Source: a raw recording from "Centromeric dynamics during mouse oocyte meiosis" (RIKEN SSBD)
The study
The collection holds confocal time-lapses of mouse oocytes in meiosis, made to follow SUMO, PIAS ligases, Sgo2 and PP2A at centromeres, and centromeric cohesion.

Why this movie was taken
It is one of several recordings of SUMO isoforms and related constructs, and one of two in its session, probably consecutive parts. Going by the folder name, the oocyte expresses tagged SUMO3 in its conjugatable (gg) form (green). Magenta is not named for this set and is probably H2B-mCherry (chromosomes). No drug or other treatment is recorded. Single panel; each frame is a maximum projection of 10 confocal planes 2.7 µm apart, so depth is lost. 112 frames, about 6.62 min apart, 0 to 734.4 min; 0.085 µm per pixel, field 30 µm. The meiotic stage at the first frame is not recorded, so time zero is only the start of filming. Whole-field jumps are probably the microscope re-centring. Images are smoothed, gamma 0.8, with one fixed contrast per channel, so a weak channel may show mostly background. Bleaching is uncorrected. Two frames are missing and black.
Question the movie was meant to answer (inferred): where is tagged SUMO3 relative to the chromosomes, and does its distribution or level change during the recording?

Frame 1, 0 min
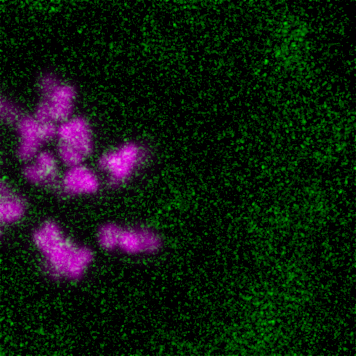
The mouse oocyte enters meiosis I with homologous chromosomes paired as bivalents, held together by crossovers and by cohesin along the sister arms. Spindle microtubules pull on the kinetochores until the bivalents align. Separase then cuts arm cohesin, while Sgo2 and PP2A protect centromeric cohesin so that sisters stay joined until meiosis II. SUMO, attached to lysines with the help of ligases such as PIAS proteins, can change how chromosome and centromere proteins bind each other. The tagged SUMO3 here probably keeps the C-terminal di-glycine needed for conjugation, so its signal should combine free protein with protein joined to targets. The movie asks where that pool sits as division proceeds.

At the start, the chromosomes, marked probably by H2B-mCherry, are already condensed into short, thick bodies. They lie as separate or touching bivalents in a loose group, part of it outside the field, with no metaphase plate. This fits prometaphase I after nuclear envelope breakdown, though the stage is a guess from chromosome form. SUMO3 is faint, but it is somewhat higher over the chromosomes than just beside them, with denser cytoplasmic patches farther away. In fixed mouse oocytes SUMO-2/3 also gathers on chromatin after envelope breakdown (PMC11496499). A few weak specks lie on chromatin, but in a projection this close to noise they do not establish centromeric enrichment.

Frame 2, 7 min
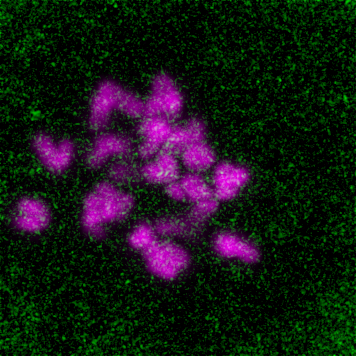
The bivalents are still in prometaphase I, turning and shifting a little but not yet aligned. Re-centring has brought the whole group into view, so most of the apparent displacement is not chromosome movement. The bivalents spread over roughly 20 µm, with two lying apart from the rest on one side and no plate formed. Neighbours keep much the same arrangement, but the outlying rod-shaped bivalent now looks shorter and more tilted, and the bivalent pair beside it has changed outline. This fits rotation as kinetochores and arms meet microtubules, probably with attachments still unstable, though tilt in depth would look the same. One newly visible bivalent is V-shaped, as expected if its homologues are held by a crossover.

SUMO3 remains weak, and the cytoplasm farther out is slightly brighter than the zone around the chromosomes. That zone may hold the forming spindle, which often excludes organelles, but no tubulin marker shows this. Weak flecks over chromatin still do not mark repeatable centromeric sites.

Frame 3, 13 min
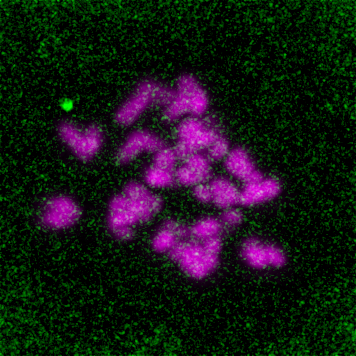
The bivalents are still reorienting in prometaphase I, with no plate forming. Most of the group has shifted together, probably through oocyte drift or re-centring, but smaller relative changes remain. One upper bivalent has swung from nearly upright to oblique, while two on the opposite flank now touch end to end and the compact one has become elongated. A faint bivalent near the lower cluster looks brighter and more compact, perhaps because it tilted or entered a sampled plane. These changes fit microtubules turning bivalents before stable biorientation, although depth could produce some of them.

SUMO3 now shows a distinct body, about 1 µm wide, in the cytoplasm beside the V-shaped bivalent. A dim patch held nearly the same position relative to that bivalent at 7 min, so this is probably the same body. It may have gained SUMO3, or simply moved into focus between widely spaced planes; an autofluorescent granule is also possible. It lies off the chromatin, and SUMO3 still marks no consistent centromeric sites.

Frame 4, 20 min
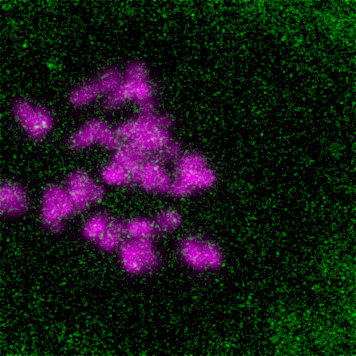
The bivalents remain in prometaphase I, unaligned, but much of this interval's motion is collective. Beyond the sideways jump, probably re-centring, the group has turned by roughly 5° with neighbours largely in order. This suggests bivalents coupled through a shared, probably immature spindle, or simple rotation of the oocyte. Some also reorient individually: the V-shaped bivalent now projects as a compact oblong, the two touching end to end have overlapped into one mass, and the cluster opposite them resolves into two bodies. Tilt in depth could explain each, and no plate is forming.

SUMO3's bright cytoplasmic body is gone from its place beside the V-shaped bivalent. Only a dim patch remains, about 3 µm from the expected position, so the body has moved, left focus or faded; the earlier brightening is weak evidence of SUMO3 gain. The low-SUMO3 zone has shifted with the chromosomes, with brighter cytoplasm now visible beyond it, which argues against uneven illumination and for a real perichromosomal region. Weak specks on chromatin still do not mark centromeres consistently.

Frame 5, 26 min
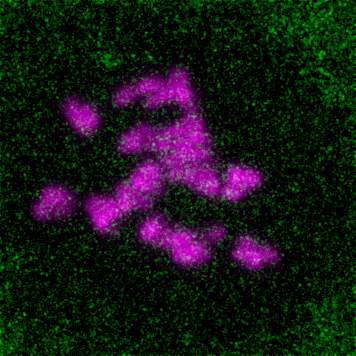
The bivalents are still rearranging individually in prometaphase I, and one near the centre now moves apart from the shared drift. After allowing for the whole group's shift, mostly re-centring, it has moved about 1.3 µm out of the central mass and now lies end to end with the pair beside it. That is far enough to suggest a microtubule pull or push on this bivalent, though depth overlap could alter its outline. In the lower row, two compact bivalents have drawn into one overlapping mass, while the small faint one has moved about 1 µm away from the central group. Such mixed directions suggest unbalanced attachments; no plate is forming.

SUMO3's dim cytoplasmic patch persists near the outlying bivalent, about 1 µm from where the shared drift would carry it, so it is probably a real, mobile structure. The low-SUMO3 zone still surrounds the chromosomes, but its outer edge follows them only partly. Specks on chromatin still show no repeated centromeric pattern.

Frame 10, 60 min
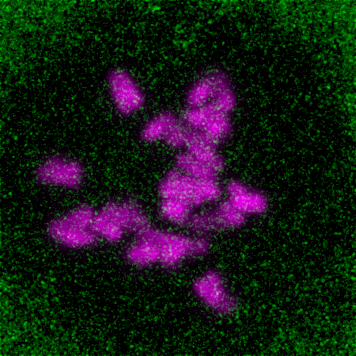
The bivalents are still in prometaphase I, turning together as a group while exchanging neighbours inside it. The three outlying bivalents and the cluster between them have rotated by about 20–25°, with the largest later step in the last interval, yet the outliers remain up to 18 µm apart. This suggests a turning spindle or oocyte, not congression. Independently, the inner bivalent of the lower chain left its partner within about 13 min and joined the central mass, widening the gap between them from about 2 to 5 µm, probably through microtubule forces. A thin bivalent slid out beside the right-hand one, and the top bivalents now outline a small loop, perhaps a ring bivalent with two crossovers or just overlap.

SUMO3's bright cytoplasmic body reappeared three times beyond the upper rod but is now absent or dim, so focus probably explains its flicker better than SUMO3 gain. The low-SUMO3 zone now has brighter cytoplasm on most sides; chromatin specks still do not persist at centromeres.

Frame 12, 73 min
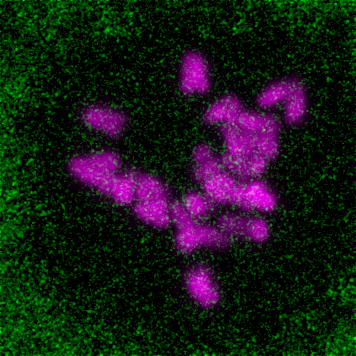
The bivalents are still unaligned in prometaphase I, and the whole set is now rotating almost as a rigid body. The three outlying bivalents turned together by about 22° in 13 min, in two nearly equal steps and faster than before, while the distances between them changed by less than 1 µm (the longest is still about 18 µm). This points to the whole oocyte, or an immature spindle carrying all the bivalents, turning roughly within the image plane; it is not congression.

Once that rotation is allowed for, a few bivalents also move on their own. The bright bivalent of the flanking pair shifted inward by over 1 µm to meet the central mass, parting from its neighbour, and a compact body separated from that mass, probably through unbalanced microtubule forces. The loop suggested earlier as a ring bivalent opened into a free-standing arch, so overlap with a neighbour now explains it better.

SUMO3 stays low around the chromosomes and higher in the outer cytoplasm, with no bright body and no lasting centromeric signal.

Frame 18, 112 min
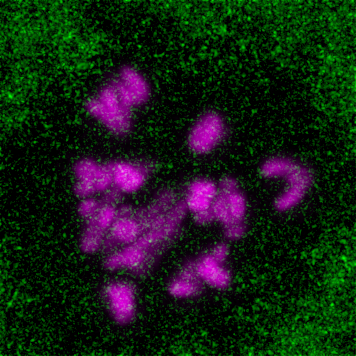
The bivalents remain in unaligned prometaphase I, but shared rotation is giving way to individual rearrangement. Until about 93 min the outlying bivalents turned together, more slowly than before, and their spacing changed little. They then moved independently: the longest axis of the group shortened from about 18 to 16 µm, while another pair of outliers moved 2 µm farther apart. Rigid rotation alone no longer explains this, although movement in depth could contribute.

The clearest move is by the bivalent that headed the flanking chain. It broke away, then closed on its outlying neighbour from about 5 to 2.7 µm between 93 and 99 min and stayed there. That speed suggests microtubule-driven transport. The central mass has also loosened into smaller groups, probably as bivalents spread around a growing microtubule array; no plate has formed. The arched bivalent has opened wider but stays continuous.

SUMO3 in the outer cytoplasm has risen by about half since 73 min and roughly doubled since the first minutes, which suggests accumulation more than a shifted view. Over the chromosomes it has instead faded to little above the surrounding low zone, so the weak chromatin excess of the start is being lost. There are no consistent centromeric foci.

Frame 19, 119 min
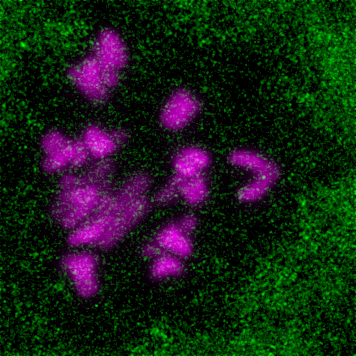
The bivalents are still in unaligned prometaphase I, and two kinds of movement now run together: a shared turn and local exchanges between neighbours. Apart from the roughly 3 µm sideways jump, probably re-centring, the outer bivalents turned the same way by about 4–9° while their spacing changed by less than 1 µm. Shared rotation is therefore continuing, so the earlier suggestion that it was giving way was too strong.

Two neighbouring pairs rearranged in opposite directions, from side by side to stacked along the group's long axis, which one common rotation cannot produce. One bivalent in each pair also looks shorter, probably from tilting in depth. Microtubules pulling and pushing on attachments not yet stable would explain this, though overlap could mimic part of it. The arched bivalent has straightened into a sharper V, still continuous, consistent with homologues remaining linked.

SUMO3 stays higher in the outer cytoplasm than around the chromosomes, and its weak specks still mark no consistent centromeric sites.

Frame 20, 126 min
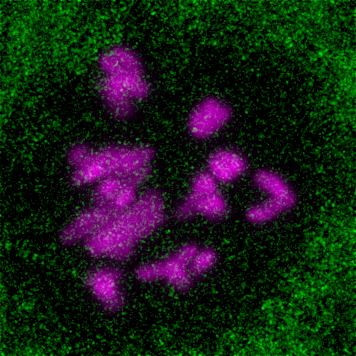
The bivalents are still unaligned in prometaphase I, but their shared turn has nearly paused while neighbours keep rearranging. Once a common jump of about 2.3 µm, probably re-centring, is set aside, the outer bivalents have turned only about 1° and kept almost the same spacing. The rotation is therefore intermittent.

Against that steady frame, the round bivalent near the V has separated from its partner, from about 2.3 to 3.2 µm, and the partner now shows two lobes. In the lower cluster, two compact bodies have given way to branched, extended arms, possibly a cross-shaped bivalent with a crossover, though overlapping neighbours could look the same. Several bivalents in the central mass now lie as parallel oblique bars. Local microtubule pulling may be stretching them along one axis, but the others point elsewhere, so this is not yet common biorientation.

SUMO3 remains low around the chromosomes and higher farther out; a speck at one end of the isolated oblong bivalent is not repeated on the others.

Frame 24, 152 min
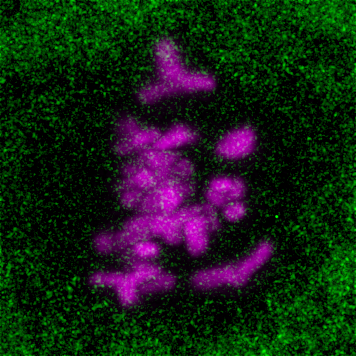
The bivalents are leaving rigid rotation behind and regrouping into a narrower column, still in prometaphase I and without a plate. Across the group, the width has fallen from about 20 to 15 µm while the length stays near 22 µm. The line from the uppermost body to the V swung by about 35° in fairly steady steps, but the line to the compact lower bivalent turned only about 5°, so bivalents on one flank are sliding past the rest. This could be early gathering around an elongating microtubule array, though turning of a three-dimensional group could also narrow its projection.

Microtubules are probably also pulling harder on individual bivalents. The V opened from roughly 60° to 140° yet remains continuous, as expected if its homologues stay linked. The uppermost body now shows three arms; it is the pair of bivalents that came together at 93–99 min, so the arms are more likely two overlapping bivalents reorienting than one unfolding. The two-lobed bivalent left its ring-shaped neighbour after 139 min and joined the central mass.

SUMO3 remains low around the chromosomes; its one sharp speck lies off chromatin.

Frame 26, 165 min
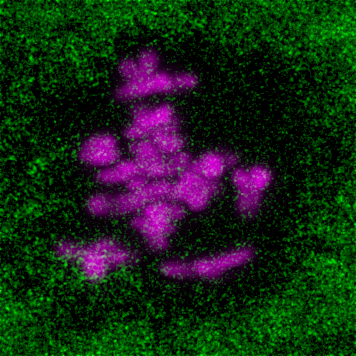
The bivalents are still in prometaphase I, and the gathering into a column at 152 min has not lasted: the group has shortened from about 23 to 20 µm and widened from 15 to 18 µm, so that narrowing was not lasting congression. Traffic runs both ways. The isolated oblong bivalent left its place by 159 min and probably joined the central mass, a move of over 3 µm. The compact two-part body then seems to have travelled outward by about 3 µm, although overlap makes both identities uncertain. A round body appears on the opposite flank, perhaps rising from another depth.

Several elongated bivalents, including the V, now almost straight but unbroken, lie roughly parallel and across the group's long axis. Microtubules may be starting to stretch linked homologues along a common spindle axis, an early step toward biorientation, but there is no plate yet.

SUMO3-rich cytoplasm now reaches the cross-shaped lower bivalent, so the specks over it are probably projected cytoplasm rather than centromeric signal.

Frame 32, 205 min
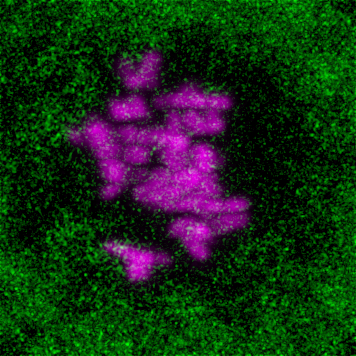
The bivalents are gathering again in prometaphase I, and scattered ones on both flanks are rejoining the main group. The group first spread to about 21 µm across by 179 min, then narrowed to about 18 µm in one step and 16 µm by 205 min, while its length stayed near 19–20 µm. In that step the outlying body crossed to the central mass and the round body opposite merged into its flank, fast enough to suggest transport along microtubules. The straightened V approached more slowly and shortened, perhaps by tilting or losing tension. The lower cross-shaped bivalent remains apart, so there is still no plate, though several bivalents keep their parallel alignment, consistent with a shared spindle axis.

The two bivalents that shared the uppermost body have come apart: a two-armed one and a rod now lie about 4–5 µm from each other.

The low-SUMO3 zone did not shrink with the group and extends well past it on one side, so chromatin alone does not define it; spindle exclusion remains plausible. No consistent centromeric SUMO3 appears.

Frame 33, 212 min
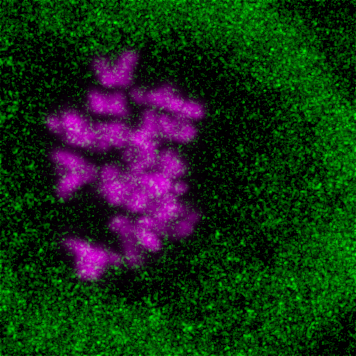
The bivalents are still in unaligned prometaphase I, and their gathering into a column continues while the shared turn resumes. Beyond the sideways jump, mostly re-centring, the top V-shaped bivalent, the bars below it and the lower cross-shaped bivalent all turned the same way by about 6–7°. The group narrowed from about 15 to 13 µm at nearly constant length. Part of this is the tilted column turning upright, but the bivalents protruding from its lower flank also drew inward and became dimmer and oblique, probably through microtubule forces combined with tilt in depth.

On the opposite flank, the beaded body opened into a two-armed shape and parted from its upper neighbour, while a dim arm from the lower cluster now almost reaches the cross-shaped bivalent. Overlap could produce either change; no plate has formed.

SUMO3-rich cytoplasm now appears as a curved band around the low zone, with bivalents off-centre inside it. This fits exclusion by a spindle larger than the chromosome group, though an organelle-rich shell is possible. Centromeres remain unmarked.

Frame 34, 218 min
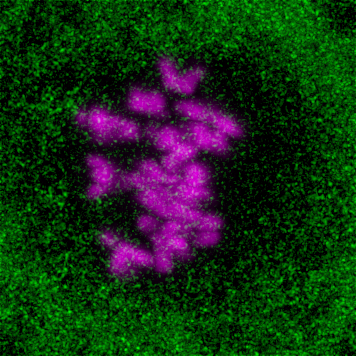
The bivalents remain in prometaphase I, and the gathering into a column has stalled: the group is about 14 µm wide and 18.5 µm long, little different from before. A shared shift of nearly 3 µm is probably mostly re-centring. Against it, the top V-shaped bivalent moved on its own, sliding about 2 µm across the end of the group and turning by about 20° while its arms stayed joined. It left the short bar below it and approached the longer oblique bivalents on the other flank, which suggests microtubules carrying linked homologues as one unit.

The beaded bivalent also parted from the central mass, while the lower cross-shaped one now nearly touches its neighbours. Such opposing moves fit attachments still being made and lost, although overlap in depth could open or close these gaps.

SUMO3 stays low around the chromosomes. One speck lies over the beaded bivalent in both frames, but at its brightest chromatin and without counterparts elsewhere, so it does not establish centromeric SUMO3.

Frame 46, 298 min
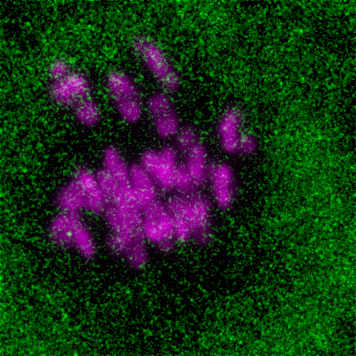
The bivalents are probably coming under tension along a common spindle axis, the strongest sign so far of biorientation, but this is still prometaphase I because alignment is incomplete. Many are now straight, often two-lobed rods lying nearly parallel, as expected if kinetochores pull linked homologues toward opposite poles. The rods turned progressively by some 30–40°, while the line from the top V-shaped bivalent to the lower cross-shaped one turned the same way until 271 min, so the spindle or oocyte is probably rotating too.

The main mass then reshaped into a broad band about 15 µm long, with many rods pointing across it. Four bivalents meanwhile became separated on one side, probably drawn or left toward one pole. The earlier column may therefore have been a loose plate seen edge-on rather than chromosomes along an elongating array.

SUMO3 stays low around the band, while the outliers reach SUMO3-rich cytoplasm, which probably overlies them in projection. One bright speck on a lower bivalent has no counterparts, so centromeric enrichment remains unsupported.

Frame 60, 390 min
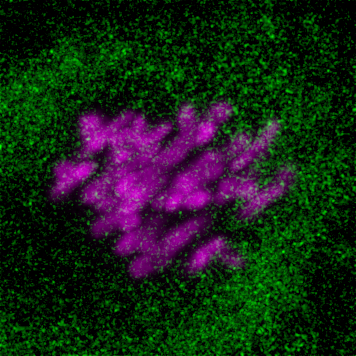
The bivalents now share a spindle axis more clearly: nearly all are straight or two-lobed rods lying close to parallel, as expected when kinetochores pull linked homologues toward opposite poles. The rods turned by roughly 75–80° in progressive steps and stayed mutually aligned. The flanking bivalent with a dim side arm swung round with them, so the whole spindle, or the oocyte, probably rotated.

Meanwhile the outlying bivalents rejoined the group. Most had closed the gap by 331–344 min, while the last rod stayed apart until after 357 min and reached the group's edge by 377–390 min. The 298 min separation was therefore temporary, and these bivalents were probably congressing late, although turning in depth could also close gaps. The group remains about 18 µm deep along the rods' axis, so this is late prometaphase I rather than a tight metaphase plate, and no homologues have visibly separated.

SUMO3 stays low around the chromosomes, with brighter bands on opposite sides and dimmer cytoplasm beyond. That favours a shell around the spindle; centromeres remain unmarked.

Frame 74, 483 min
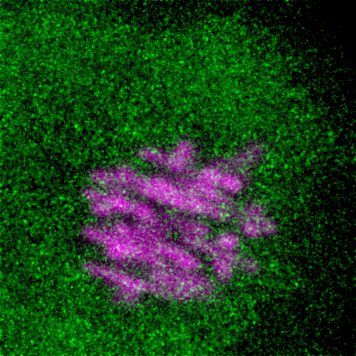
The bivalents have formed their most plate-like arrangement so far, then loosened again, so biorientation is probably advanced but not secure. Between 404 and 423 min the main group tightened while a few bivalents trailed toward one pole. By 444–463 min these had largely drawn in, with most chromatin within about 10 µm along the rods' axis and one arm still protruding. By 483 min the group again spanned about 16 µm, with small bodies scattered on one flank. Oscillating or unstable attachments could cause this, as could a plate tilting in depth. The rods turned together by about 55°, and the presumed oocyte edge swung the same way, so whole-oocyte rotation probably contributes. No two homologue sets have separated.

SUMO3-rich cytoplasm now ends at a dark margin about 3–5 µm from the chromosomes, probably the oocyte edge. The spindle may have neared the cortex, as known in mouse oocytes, though drift or rotation is possible.

SUMO3 over the chromosomes overtook the signal beside them at about 417–430 min. By 457 min it was roughly three times its 390 min level, while H2B changed little, so bleed-through is not the cause. Part of it lies in a band of cytoplasm across the equator, between darker flanks, so weak chromatin binding and equatorial cytoplasm cannot be separated. By 483 min the surroundings had caught up, and no centromeric foci appear.

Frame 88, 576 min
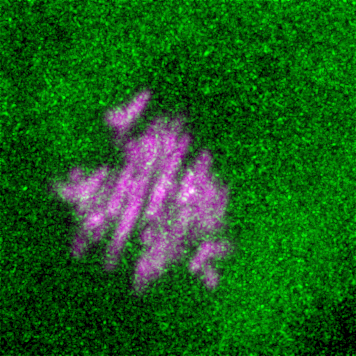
The bivalents are probably being stretched along a shared spindle axis that is itself swinging, still without a tight metaphase I plate. The group deepened to nearly 19 µm along the rods by 516–530 min, then drew in to about 14 µm. The rods stayed parallel while turning by about 100°, roughly 1° per minute. The group's outline and the presumed oocyte edge also turned the same way, but only by some 35–45° and mostly before 536 min; afterwards too little of the edge was in view to follow. Whole-oocyte rotation can explain part of the turn, while the rest suggests the spindle axis swinging inside the oocyte or tilting in depth.

Several rods now run 8–10 µm without a visible break. Kinetochore pulling on homologues still linked by crossovers and arm cohesin could stretch them so, or two bivalents may overlap end to end. One V-shaped bivalent parted from the mass by 576 min, so congression remains insecure; no anaphase is visible. The chromosomes now lie farther from the oocyte edge, which weakens the suggested approach to the cortex.

SUMO3's low zone extends past both ends of the rods, supporting spindle exclusion. From about 549 min SUMO3 is brighter along the rods than in the gaps between them, with a few short patches, more than steady H2B bleed-through would give. This supports weak SUMO3 on the chromosomes, though the patches are not paired as centromeres would be.

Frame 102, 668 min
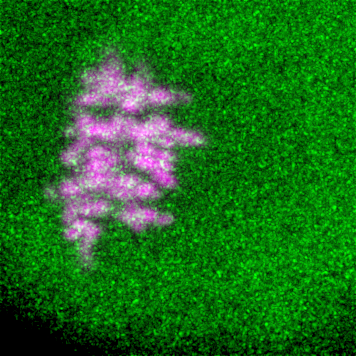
The bivalents have gathered into their clearest metaphase I plate so far, probably because more homologue pairs are held under balanced, opposing pulls. The separated V-shaped bivalent approached by 589 min and joined the group's edge by 609–622 min. The group then became a band about 18 µm long, with most chromatin within 9–10 µm along the rods' axis. A few arms still protrude, so alignment remains imperfect. By 668 min gaps divide some rows, but others span the band continuously. Two whole homologue sets have not separated, so anaphase is not established.

The rods turned by roughly 70° and the band turned with them. The presumed oocyte edge swung by at least a similar angle in the same direction, so whole-oocyte rotation probably carried the spindle round.

SUMO3 is now plainly higher on the chromosomes than beside them, by about a quarter to two fifths, and it follows the rows of rods with dimmer gaps between. H2B rose too little for bleed-through to explain this, and projected cytoplasm should fill the gaps equally. Endogenous SUMO-2/3 also lies on metaphase I chromosomes in fixed mouse oocytes (PMC11496499). Some patches are brighter, but they form no paired centromeric pattern. SUMO3 is lowest on one pole-facing side of the plate, consistent with spindle exclusion, while the outer cytoplasm looks brighter and more even.

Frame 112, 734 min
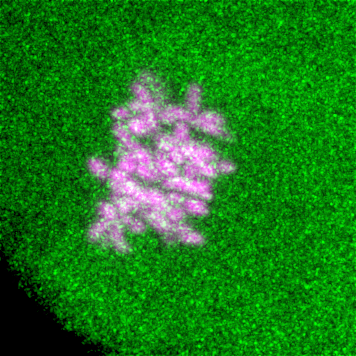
The bivalents hold a compact metaphase I-like plate but do not enter anaphase: the band shortens from about 18 to 15 µm, mostly by 715–721 min, while some arms still protrude. Tightening or tilt in depth could shorten it. The rods became oblique by about 45° up to 715–721 min, with less clear rows, then partly swung back as the rows reappeared. The plate's long axis turned only about 10° and the oocyte edge hardly moved, so rods tilting within the plate, or a plate tipping in depth, fits better than the whole spindle rocking.

The movie ends with no two homologue sets apart after more than 12 hours. Two sister oocytes expressing SUMO3 in the same session separated their homologues at about 640 and 670 min, so neither imaging nor SUMO3 expression blocks division by itself. This oocyte is later than they were, though its starting stage may differ. Insecure attachments may be sustaining the spindle checkpoint.

SUMO3 ends far brighter in the cytoplasm than at the start, perhaps through continued synthesis, with little contrast left beside the plate. It remains about a quarter higher along the rods than in the gaps, consistent with a chromosome-associated pool. A bright spot over chromatin at 681 min did not last and patches are not paired, so a specifically centromeric pool is not shown.

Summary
In meiosis I, microtubules pull on the kinetochores of bivalents, whose homologues are held together by crossovers and arm cohesin, until opposing forces align them. Here the bivalents began condensed and scattered, probably in prometaphase I. From 0 to about 126 min they turned intermittently as a group while some exchanged neighbours, as expected of unstable attachments. They formed loose columns at 152 and 205–218 min, with a looser arrangement between. By 298 min many were straight, nearly parallel rods, and by 390 min nearly all were, suggesting tension along a shared spindle axis. They came close to a plate at 444–463 min, loosened by 483 min, then gathered into the clearest metaphase I-like band by 668 min. The band was shorter by 734 min, but arms still protruded and no homologue sets had separated. The rods kept turning; the oocyte edge often turned the same way, so whole-oocyte rotation explains part of this, with spindle swinging or tilt in depth probably adding more. SUMO3 was weak at first, slightly higher over the chromosomes, then mostly cytoplasmic with a low zone around them. Late in the movie it brightened throughout and became higher on the chromosomes than beside them.

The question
The movie answers this in part, and both place and level change. At 0 min SUMO3 is weakly higher over the chromosomes than beside them. That excess fades over about two hours while the outer cytoplasm brightens, and at 298 and 390 min the chromosomes are no brighter than the low zone around them. Over the chromosomes SUMO3 rises from about 417 min, first with an equatorial band of cytoplasm. From about 549 min to the end it follows the rods, roughly 25–50% above the gaps between them. H2B rises far less, and the same H2B level gave little SUMO3 signal at 390 min, so bleed-through cannot account for it. This supports a chromosome-associated pool, as reported for endogenous SUMO-2/3 in fixed mouse oocytes (PMC11496499). Free and conjugated SUMO3 cannot be separated. Patches on the rods are not paired or lasting, so centromeric SUMO3 is not shown. Sister SUMO3 recordings do show compact foci on chromosomes around and after anaphase I, so the method can reveal bright ones; a small or brief pool remains untested.

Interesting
1. *Anaphase did not occur in over 12 hours.* Two sister SUMO3 oocytes in the same session divided at about 640 and 670 min, so imaging or SUMO3 expression alone does not prevent it. Insecure attachments may sustain the checkpoint here, or this oocyte may have started later. The absence is clear within the field; the cause is a guess. Film longer from a known envelope breakdown, compare SUMO3 dose, and inhibit Mps1 to test checkpoint dependence.

2. *SUMO3 leaves and then returns to the chromosomes.* The late rise may reflect more protein made, or more conjugation or binding at chromosomes as metaphase approaches. I am fairly confident of the late excess, less so of its cause. Compare non-conjugatable SUMO3, block conjugation, and image single planes with a centromere marker.

3. *A SUMO3-poor zone extends beyond the chromosomes, then becomes less distinct.* A spindle may exclude SUMO3-bearing organelles or complexes; mitochondria and endoplasmic reticulum are known to gather around this spindle (PMC6959240). Later accumulation or a changed view may mask the zone. I am fairly confident of the zone, less so of the mechanism. Image tubulin and organelle markers in single planes, with brief nocodazole treatment and an inert fluorescent protein as control.

